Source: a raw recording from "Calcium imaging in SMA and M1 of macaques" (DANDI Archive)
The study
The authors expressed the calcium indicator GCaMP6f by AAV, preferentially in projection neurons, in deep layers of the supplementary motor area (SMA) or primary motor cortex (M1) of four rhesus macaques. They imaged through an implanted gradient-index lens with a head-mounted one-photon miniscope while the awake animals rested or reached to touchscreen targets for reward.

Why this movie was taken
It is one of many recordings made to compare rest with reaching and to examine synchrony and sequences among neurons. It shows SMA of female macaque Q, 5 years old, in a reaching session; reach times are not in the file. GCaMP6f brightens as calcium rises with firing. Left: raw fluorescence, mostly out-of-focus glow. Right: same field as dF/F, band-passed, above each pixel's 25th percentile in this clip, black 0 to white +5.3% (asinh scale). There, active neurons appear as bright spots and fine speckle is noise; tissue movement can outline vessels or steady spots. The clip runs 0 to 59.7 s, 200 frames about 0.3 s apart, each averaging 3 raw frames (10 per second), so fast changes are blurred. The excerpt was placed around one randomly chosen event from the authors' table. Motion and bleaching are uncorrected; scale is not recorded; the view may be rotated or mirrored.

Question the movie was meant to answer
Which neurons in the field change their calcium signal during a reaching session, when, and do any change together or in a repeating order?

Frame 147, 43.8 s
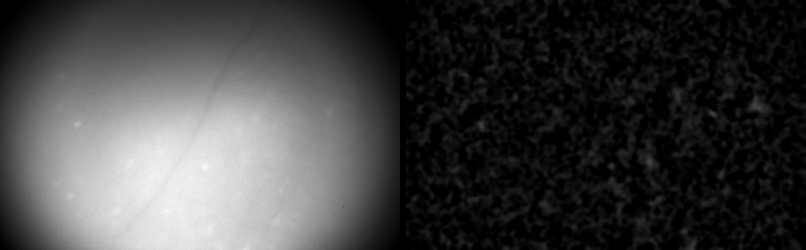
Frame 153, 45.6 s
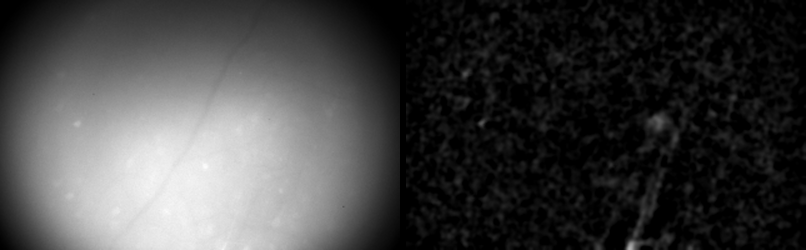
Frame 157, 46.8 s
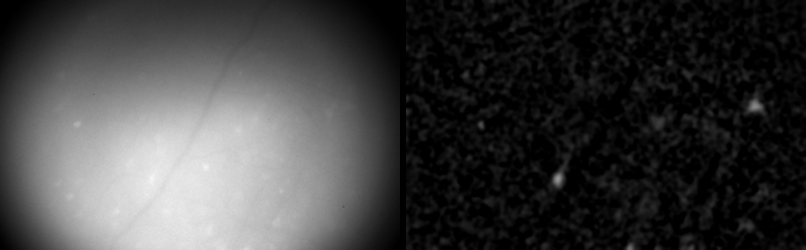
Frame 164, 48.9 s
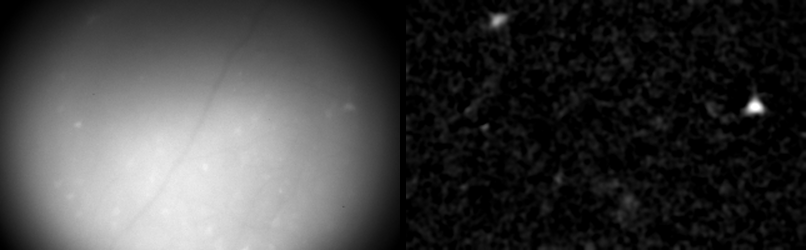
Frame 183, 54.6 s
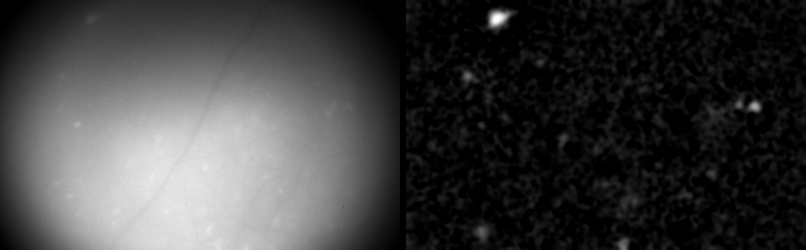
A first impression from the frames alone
A long, straight, two-stranded process lights up within about half a second with no soma visibly attached. Frames: the process is faint at 45.0 s, strong at 45.6-45.9 s and largely gone by 46.8 s. Its far part fades before its base. It follows no dark vessel in raw fluorescence, and the main vessel is not outlined at that time. Established: deep-layer projection neurons have long apical dendrites that support back-propagating spikes and dendritic calcium spikes. Inference: this is probably an apical dendrite, or two parallel ones, which is unusual to resolve in one-photon miniscope data from macaque. The passing resemblance to vessel walls (two parallel lines) keeps a thin vessel or a movement edge as the alternative.

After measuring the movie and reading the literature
A macaque neuron's long dendrite flashes with calcium
A thin, straight, partly doubled process in a monkey's movement-planning cortex brightens along its visible length for about a second, together with a bright spot at its foot, and a very similar one flashes once in a second recording, which fits the main dendrite of a deep neuron although no cell body is shown whole.

What could not be tested comes first: no whole cell body is in view, frames averaged over 0.3 s cannot give the direction of spread, and the two events found both fell on a field-wide brightening.

Deep pyramidal neurons send one long apical dendrite toward the cortical surface. The authors imaged SMA perpendicular to that surface, so such dendrites should lie in the picture. Is the bright line at 45-47 s one of them, or a vessel edge revealed by movement?

The line is real. It is in the raw panel, stands 3 to 10 noise SDs high along its length, and none of 120 sideways copies of its path comes near. It has a single stem, two strands 8-10 pixels apart, then one line. No dark vessel lies on it, the tissue moved at most about 0.1 pixel, and displacement explains under 1% of it. A small dip in landmark contrast is mostly dilution by the brighter glow. Brightening alone is not enough: of nine similar field-wide rises in two movies, the process lit in two.

Two details of the first reading fail. A bright spot sits at the foot of the stem on the cut-off edge, so a soma may be attached. And there is no tip-first fading: the stem drops fastest, while foot and process are level by frame 157.

The best support is a repeat. In rec_16120161 a process with the same strand spacing and merging tip lights once, within a few pixels of the place predicted by registration; mirrored, flipped and displaced templates fail. In the resting movie it is absent. Two visible cell bodies in these two movies carry similar straight processes that light with them. Orientation adds little, since the main vessel runs nearly the same way.

Could the imaging have made it? Averaging and choice of excerpt cannot draw a line that matches in a second file. But one-photon images stack depths, so the two strands could be crossing dendrites, and one of three comparison processes is partly doubled too, so lens doubling stays open.

The best account is an apical dendrite of a deep projection neuron (about 85%); that both strands are one cell is only about even. Back-propagation or dendritic spike is untested. The nearest paper I opened is two-photon imaging of apical dendrites in macaque motor cortex (PMC8211867); the source paper names dendritic segments only as rejected profiles. What remains new is a side view in deep SMA, two events in one monkey: a new case of a known kind.

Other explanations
1. Vessel or wall outlined by movement or focus: no dark vessel on the path, shift within about 0.1 px, displacement R2 0.006, landmark contrast change mostly dilution. Orientation near that of the main vessel does not help to exclude it. About 4%.
2. Haemodynamic or glow-linked signal: 7 of 9 field-wide rises lack it, but 2 of 2 events fall on one. About 4%.
3. Two neighbouring neurons' dendrites in a bundle active together, or crossing in projection: fits strands that meet again; shared field-wide drive makes joint firing easy. About 25%.
4. One process doubled by the lens or by depth: of 3 comparison processes, 1 shows a shallow double peak in its middle third (rec_16120162, peaks 3 px apart), 1 is single throughout, 1 is single for two thirds and too weak beyond. My separation of 8-10 px is wider, and single-double-single is not what a simple tilt gives; lens aberration was not measured. About 20%.
5. Axon: about 5%.
6. Processing or duplicate frame: rejected; in raw panel, no duplicates, matched in a second file.
(3 and 4 divide the 'dendrite' reading; they are not alternatives to it.)

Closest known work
Nearest: PMC8211867 (opened by passage), two-photon calcium signals in apical dendrites of macaque PMd/M1, some traced to layer 5. Same: apical dendritic calcium in awake macaque motor cortex. Differs: superficial, two-photon, decoding. Left as new: only that a long process in deep SMA can be seen from the side by one-photon miniscope, in 2 events.
PMC12192352 (opened): same data; dendritic segments only as rejected profiles.
PMC6974354 (opened by passage): mouse V1 layer 5; soma, trunk and tuft highly correlated, branch-specific events rare, kinetics slower in soma. Same: whole-branch co-activation. Differs: species, area, two-photon.
PMC8329299 (opened by passage): comment on two-photon dendrite and one-photon miniscope imaging in macaque; no one-photon dendrite in the passages.
PMC8382832 (opened by passage): macaque V1 miniscope; no dendrite passage returned.
PMC9588025 (opened by passage): deep two-photon GRIN imaging in rabbit and monkey; no monkey apical transient in the passages.

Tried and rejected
- My first single-centreline kymograph and placebo ran between the strands: the middle looked dark and the real score lay below the largest placebo. Replaced by strand-following paths, which passed.
- My earlier statement that the foot spot outlasts the process: withdrawn; equal at frame 157 and 57+-7 against 43+-10% at 156.
- My earlier statement that all other processes image as single lines: withdrawn; one of three is partly doubled.
- Selective dendritic coupling in rec_16120161 (edge spot fires five times, process lit only with the last): rejected; the spot has its own short neck in another direction and is probably another cell.
- Same path in resting rec_16120162: not found.
- Edge cell active at frames 183-200 as the same foot: centroid 8 px away, probably different.
- Structure-tensor angle of the main vessel: failed control; a check's process angles (64-72 degrees) therefore carry less weight, though made on the flattened panel.
- Raw 10 Hz onset: raw frames not available.

